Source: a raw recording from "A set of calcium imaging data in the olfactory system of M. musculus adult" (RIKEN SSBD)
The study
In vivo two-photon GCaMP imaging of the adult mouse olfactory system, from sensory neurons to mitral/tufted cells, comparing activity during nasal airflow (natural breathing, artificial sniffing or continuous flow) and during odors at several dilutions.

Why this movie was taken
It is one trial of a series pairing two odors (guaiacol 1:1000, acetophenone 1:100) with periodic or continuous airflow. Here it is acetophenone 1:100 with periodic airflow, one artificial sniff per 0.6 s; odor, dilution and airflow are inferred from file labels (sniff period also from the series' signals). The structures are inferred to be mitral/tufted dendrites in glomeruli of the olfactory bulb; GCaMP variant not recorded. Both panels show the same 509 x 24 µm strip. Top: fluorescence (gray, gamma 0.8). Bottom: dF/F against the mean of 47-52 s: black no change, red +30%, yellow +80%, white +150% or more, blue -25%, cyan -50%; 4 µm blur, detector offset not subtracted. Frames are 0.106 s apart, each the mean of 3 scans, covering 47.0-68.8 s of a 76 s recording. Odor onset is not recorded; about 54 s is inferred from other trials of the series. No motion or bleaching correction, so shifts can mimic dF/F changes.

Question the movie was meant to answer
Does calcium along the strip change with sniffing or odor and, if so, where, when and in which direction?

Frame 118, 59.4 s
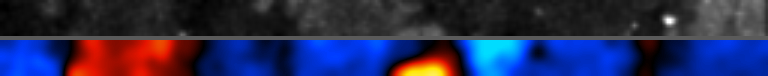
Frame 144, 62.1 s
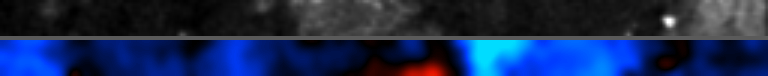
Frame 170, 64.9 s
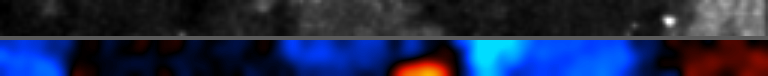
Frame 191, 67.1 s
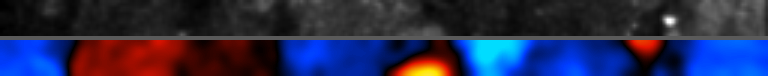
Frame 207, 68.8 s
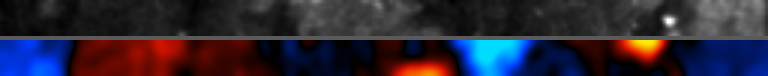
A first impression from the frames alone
After odor, several regions pulse half a sniff away from the airflow-paced glomerulus, although they crested closer to it before or during odor. Frames: during odor the focus and the opposite end crest with, or about 0.1 s after, the end glomerulus. After about 60.8 s the focus peaks in the end glomerulus's troughs (focus high at 67.1 s, low at 65.6 s). Later the opposite end and then the dim stretch rise at the same late phase. The focus switches within about one sniff, at the moment odor drive stops. Established: odors can shift sniff phase in mitral/tufted cells, and inhibition can delay firing, so a shift itself is not new. Less expected is a reversal that appears at odor removal, lasts at least 8 s and spreads region by region. Inference: candidates are release from inhibition between airflow bursts, late sensory input, or residual odor sensed in the still phase. The focus is reportedly quiet after odor under continuous airflow, which fits a need for pulsed flow.

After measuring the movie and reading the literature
After acetophenone, some glomeruli pulse between artificial sniffs
In one imaged strip of a mouse's olfactory bulb, in both of two acetophenone trials with rhythmic artificial sniffs, several spots pulsed about half a sniff out of step after the odor response ended, while two neighboring spots kept the beat; why is not tested.

Sensory input, airflow and odor were not recorded, and only one sniff period was used. So the cause is untested, and a fixed delay of 0.31 s cannot be told from a true half-cycle.

What is seen is solid for this strip. Mitral/tufted dendrites in glomeruli (identity inferred) often pulse with each artificial sniff. The end glomerulus serves as a clock: its crest stays within about 25 degrees throughout. A focus beside the middle glomerulus has no rhythm before odor, crests 0.01-0.02 s after the clock during acetophenone, and 0.31 s after it once the odor response ends, in 12 of 12 cycles in each of two trials. Dividing the strip into 72 tiles without choosing regions gives 37 and 36 antiphase tiles after odor against 3 before, and 34 of the 37 repeat. Outside the left dim stretch, 22 of 23 repeating tiles were in step before odor. The same tiles give 0/23 antiphase in each guaiacol periodic trial, and the 34 give 0/34 in each continuous-flow trial.

Several measurements narrow the claim. The left dim stretch is not in step to begin with and shifts only 70-90 degrees; guaiacol yields some antiphase there. The top spot, and less clearly the dim stretch beside the end glomerulus, are already late during odor. During guaiacol the middle glomerulus goes antiphase, even under continuous flow. So antiphase itself is not special to departed odor; the clean cases of a switch after odor are the focus and the patch near x210-265, two regions in two of two trials.

Residual odor in the still phase between clean pulses is the best guess. The focus decays over seconds with pulsed flow but is at baseline by 61.9 s with steady flow, and the top spot rises and falls earlier when flow is steady, as faster clearance would give. Against it, the first post-odor cycle is weak, and the patch, left dim stretch and top spot stay active after odor under steady flow, which airflow-locked inhibition could carve into late pulses. Both may act.

Averaging three scans per frame treats all regions alike and cannot create the difference; motion is too small. The excerpt ends before the effect does.

The nearest paper opened, PMC13066794, reports inverted ensembles after odor, not reversed timing within a sniff. The likely source, Iwata et al. 2017, could not be read and may already show this. Support is one strip, apparently one animal, two trials; odor and dose differ together in the control. Several sniff periods, a flow and odor sensor, and sensory-axon imaging would decide.

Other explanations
1. Inhibition locked to the airflow pulse, carving gaps in post-odor activity (about 35%). For: patch, left dim stretch and top spot all stay raised after odor under continuous flow (1.3-1.6x), activity that pulsed inhibition could carve; the middle glomerulus goes antiphase during guaiacol, so this circuit, or its input, can invert without odor removal; lasting OFF responses are known (PMC13066794). Against: for the focus no raised activity remains under continuous flow.
2. Late sniff response at low dose, a fixed delay and not a half cycle (about 8%). For: 0.31 s is constant; focus drifts late in odor. Against: the jump is abrupt and the delay does not lengthen as the response decays. Cannot be separated at one sniff period.
3. Motion, bleed-through, display or clock slip (about 2%). Against: a check bright-spot motion at most 0.42 px in every epoch; end and middle glomeruli in the same frames keep phase; antiphase tiles are absent in four other movies with the same processing.
More than one cause may act: residue in the focus, inhibition elsewhere.

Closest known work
- Nearest opened: PMC13066794 (passages). Mouse bulb and locust OFF responses, anticorrelated with ON responses and long-lasting. Same: odor-specific activity after offset. Differs: inversion of which units are active, not of timing within the sniff; the words 'phase' and 'sniff' gave no relevant passage. Left as new: within-sniff reversal after odor, under pulsed flow only.
- Iwata et al. 2017 (not opened). PMC12506969 (passages) describes it: sniff-induced mechanosensation drives glomerulus-specific oscillation crucial for phase coding. Same kind of preparation; may already contain this.
- PMC3626767 (passages): suggests retronasal odor could be identified by exhalation timing. Differs: slow reporter, no phase measured.
- PMC9008203 (passages): review, internal odors in exhalation, external in inhalation.
- PMC8059884 (passages): some glutamate signals return slowly after offset; no antiphase in passages read.
- PMC3027679 (passages): flow rate reshapes bulb responses; not post-odor phase.
- PMC6826284 (passages) and PMC5579037 (passages): acetophenone solubility in mucus and its enzymatic conversion; no phase.
- PMC6385289 (not opened; abstract opening): enzymatic odorant clearance.

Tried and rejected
Could not be run (no data): fixed delay against half-cycle (needs other sniff periods), sensory-axon or glutamate imaging, odor and flow recording, blank trials, other dilutions or animals.
Rejected: clock slip; motion and bleed-through; dF/F baseline effect (raw intensity used); self-sustained rhythm without pulsed flow (0/34 tiles; the same test finds 55/72 tiles in step during odor in movie 89); hand-picked regions as the cause (blind tiles agree).
Withdrawn from my first draft: that antiphase appears only after acetophenone and only with pulsed flow (guaiacol shows it during odor in the middle glomerulus, including under continuous flow); that every late region switches at odor removal (top spot and dim stretch beside the end do not); that the left dim stretch reverses.
Exception noted: in guaiacol continuous 94 the tuft at x470-520 keeps a weak 1.67 Hz signal after odor at -79 deg (0.0073 against off-frequency 0.0033); the tile test finds 1/72 tiles rhythmic there, none antiphase.
Data handling: each frame averages 3 scans, which blurs timing equally for all regions in a frame and cannot create a half-cycle difference between them. The excerpt ends at 68.8 of 76 s, so the end of the effect is not seen. Slow trends were removed in two ways (polynomial; moving mean) with the same result.

